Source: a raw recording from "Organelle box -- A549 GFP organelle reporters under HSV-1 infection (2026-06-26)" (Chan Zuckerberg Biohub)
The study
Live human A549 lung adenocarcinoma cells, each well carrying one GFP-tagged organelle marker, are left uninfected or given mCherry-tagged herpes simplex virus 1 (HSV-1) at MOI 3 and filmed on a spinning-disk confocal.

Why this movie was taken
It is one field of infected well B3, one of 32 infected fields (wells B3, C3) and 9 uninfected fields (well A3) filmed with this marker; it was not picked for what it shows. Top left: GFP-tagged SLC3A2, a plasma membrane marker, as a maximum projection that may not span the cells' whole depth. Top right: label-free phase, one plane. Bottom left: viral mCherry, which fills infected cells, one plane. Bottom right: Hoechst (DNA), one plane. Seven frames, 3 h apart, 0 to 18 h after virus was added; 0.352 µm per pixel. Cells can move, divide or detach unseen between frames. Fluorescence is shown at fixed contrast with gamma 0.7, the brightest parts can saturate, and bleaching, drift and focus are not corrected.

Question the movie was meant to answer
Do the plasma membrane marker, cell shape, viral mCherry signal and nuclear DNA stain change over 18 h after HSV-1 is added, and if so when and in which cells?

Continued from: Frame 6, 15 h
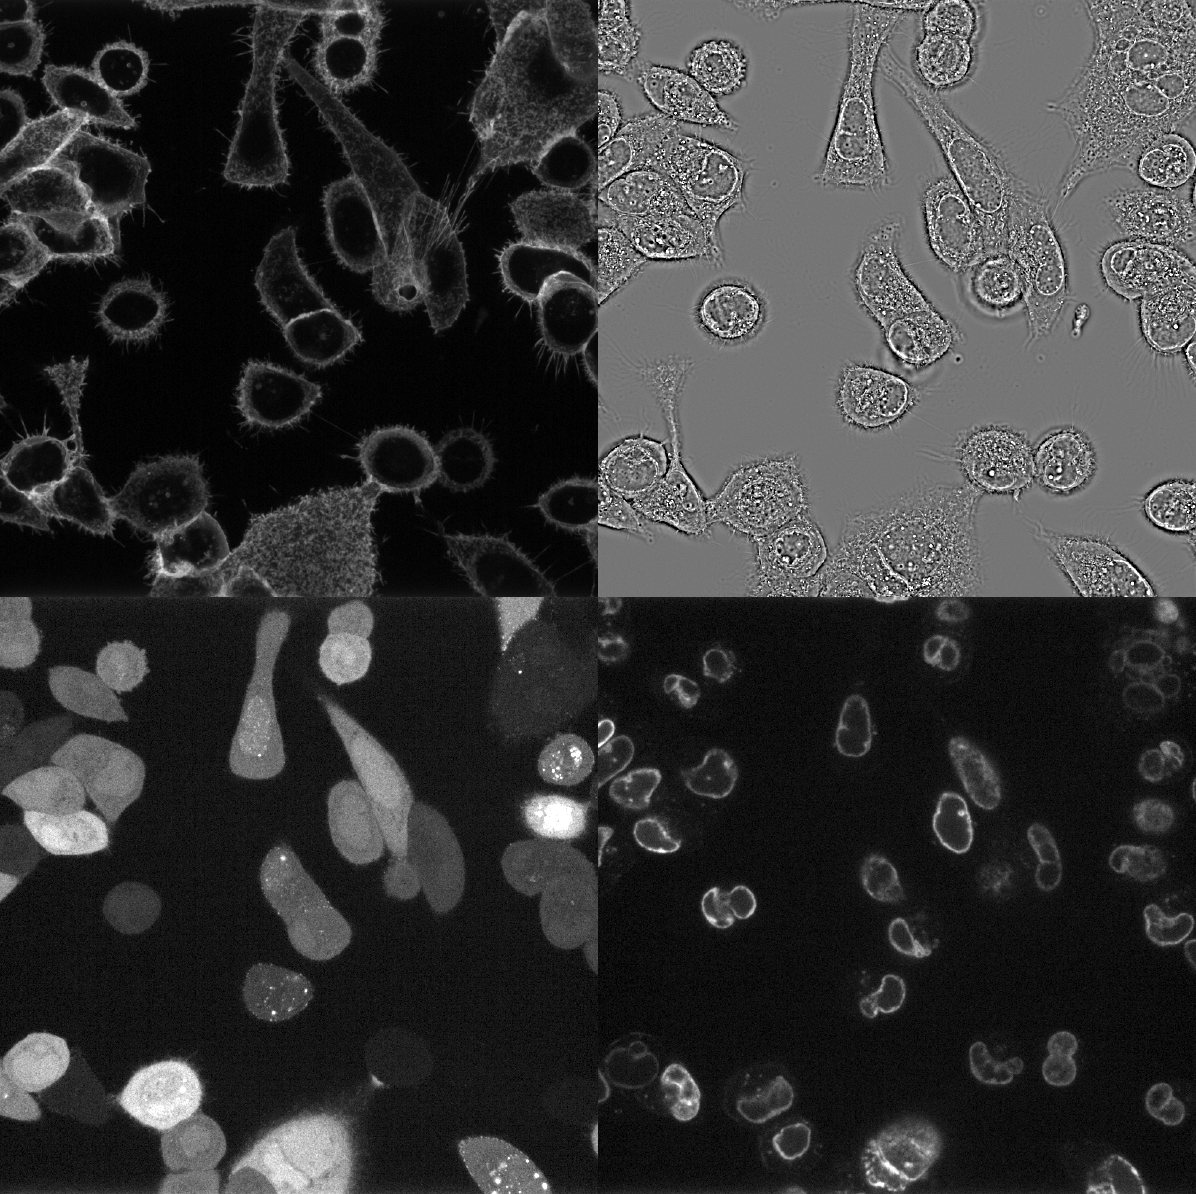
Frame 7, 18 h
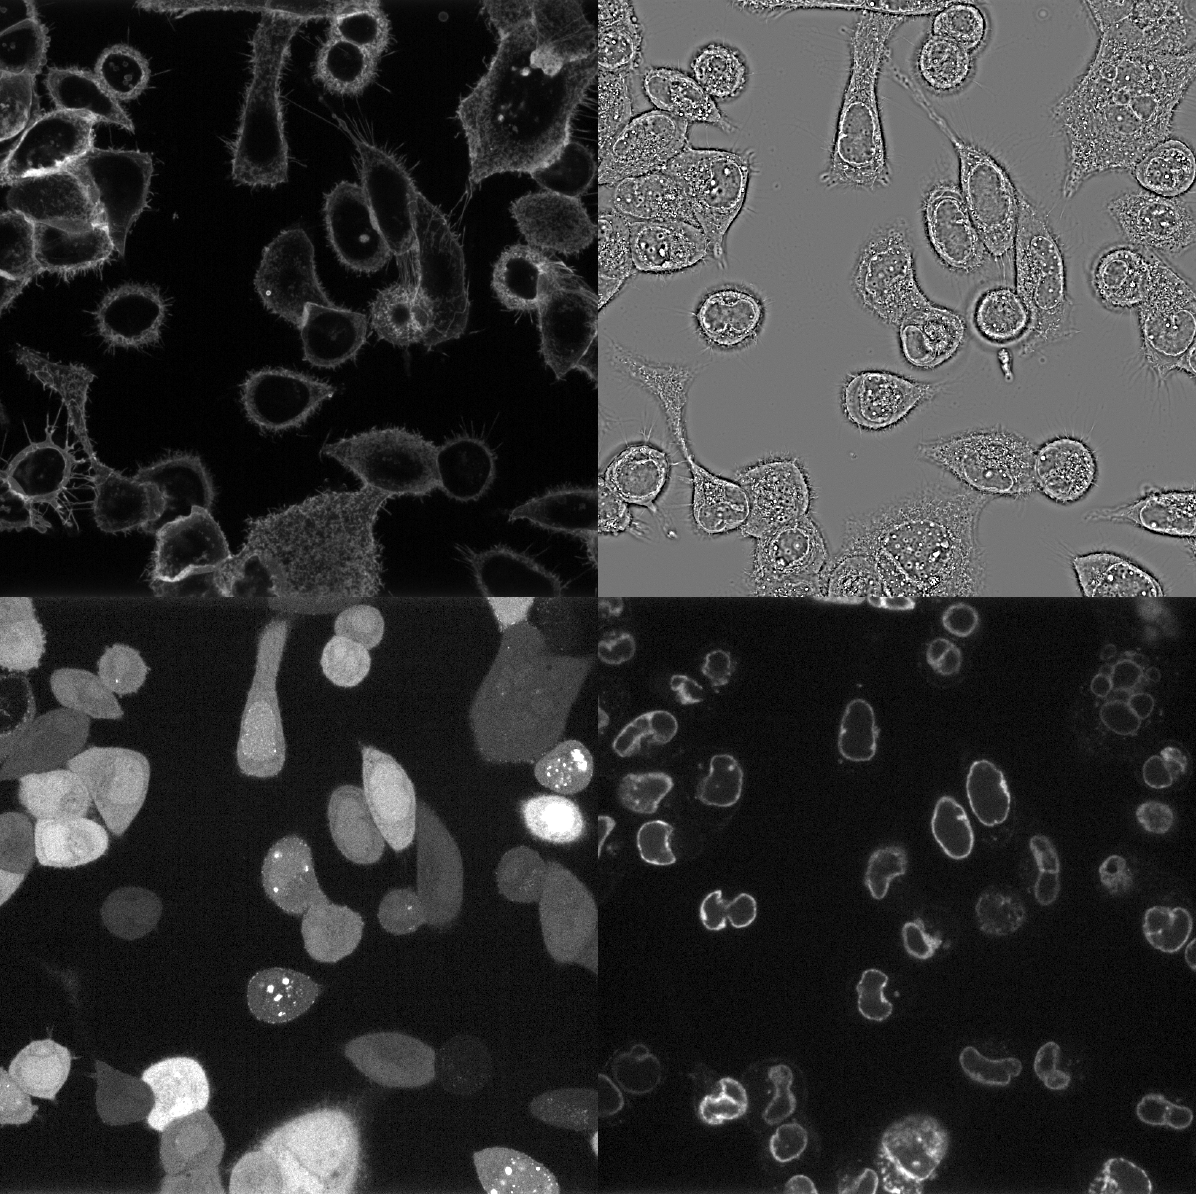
Late-infected cells are catching up in chromatin reorganisation as well as viral expression. The elongated cell that was mCherry-positive with diffuse DNA at 15 h now has a sharp Hoechst rim, a brighter nuclear mCherry signal and a shorter body, trailing SLC3A2-bearing threads. Its diffuse DNA was therefore probably a delay rather than an exception. The isolated ovoid remains weakly positive despite a strong rim, so reporter level still does not set margination.

Expression has strengthened in the large upper-right cell with many nuclear bodies and in the left-hand cell of the lower pair, both faint at 15 h; the other lower cell is only now faintly positive. The large cell again shows a dark centre, as at 12 h, after microvilli covered it at 15 h, so its height relative to the projected depth probably varies, though new internal SLC3A2 clumps allow some uptake. The brighter lower-pair cell has elongated, again showing reversible rounding.

In two punctate cells near the centre, the mCherry bodies have grown to several square micrometres each and their total area has doubled since 15 h without a consistent fall in number. That suggests growth or filling of endolysosomes or aggregates, with fusion possible.

SLC3A2 still outlines the brightest cells, with no widespread lysis by 18 h, but the large flat cell's surface signal has dropped by about a quarter since 15 h.

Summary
HSV-1 delivers its genome to the nucleus, where viral transcription and replication are known to displace host chromatin and to be accompanied by remodelling of adhesion and the cytoskeleton. Here these A549 cells began mostly flat, without detectable mCherry. By 3 h many had retracted or rounded, leaving SLC3A2-bearing fibres, while only one was clearly positive and about five were barely above background. Expression then spread asynchronously: about a third of nuclei lay in positive cells by 6 h, two thirds by 9 h, most by 12 h and nearly all by 15 h. Slow first infections, spread between cells, or both could explain the late wave.

Hoechst rims around dim interiors became common and sharper from 6 to 18 h, consistent with chromatin margination around enlarging replication compartments (PMC6832731). The long central cell kept diffuse DNA at 15 h despite clear mCherry, then formed a rim by 18 h. Shape followed a looser course: some cells expressed while extended, others rounded first and several re-spread. SLC3A2 still lined the cells at 18 h but ever more weakly, with no widespread lysis.

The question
Yes, all four change. mCherry rises from one clear cell at 3 h to nearly all by 15 h. Shape changes most between 0 and 6 h, often before detectable mCherry, and is partly reversible: SLC3A2-covered area falls from about 73% to 39% of the field by 6 h and 35% by 18 h. Rimmed nuclei rise from about 7% at 0 h to about 70% from 12 h; some rims in rounded dark cells at 3-6 h may partly reflect nuclear shape and focus. SLC3A2 redistributes as cells round, with transient clumps in one flat cell at 6 h, then fades: mean signal over cells drops about a fifth from 9 to 18 h at constant area, and the isolated ovoid's rim by about 40% from 6 to 18 h. Fixed-contrast projections cannot measure total protein, so loss from the surface, reduced synthesis and geometry remain possible.

Two other infected fields, one in another well, repeat these trends. Two fields of the uninfected well do not: cells stay spread, divide and come to cover over 90% of the field, rims stay at 0-18% of nuclei, and SLC3A2 does not fade steadily. Imaging stress or bleaching therefore explains the changes poorly, although there is only one uninfected well and handling between wells could differ.

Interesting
First, the isolated ovoid had a rimmed dumbbell nucleus by 6 h, yet its mCherry levelled off at a low value from 12 to 18 h while its SLC3A2 kept fading. Infection may have progressed with poor reporter expression, or stalled after early remodelling. The mismatch is clear; its cause is uncertain. Staining ICP4, ICP8 and a late protein after imaging would separate these.

Second, SLC3A2 is itself used by the virus: in other work CD98 heavy chain is recruited to the nuclear membrane and assists de-envelopment of new capsids (PMC8146395). No SLC3A2 ring is visible at the nuclear rim here, but the projection may miss a weak one. HSV-1 pUL56 also lowers several solute carriers at the surface (PMC7539533); whether SLC3A2 is among them could be tested by surface labelling with and without pUL56.

Third, mCherry puncta grew: between 15 and 18 h their total area doubled in two cells near the centre without a consistent fall in number. Growing aggregates or filling endolysosomes fit better than fusion alone; LAMP1 imaging and faster stacks would test it.

Fourth, mCherry-positive cells can re-spread, as the punctate lower ovoid does at 15 h and the brighter lower-pair cell at 18 h. Viral pUL7-pUL51 is known to stabilise focal adhesions (PMC5215335). I am fairly sure of the shape change, but not the mechanism; paxillin and actin imaging would test it.

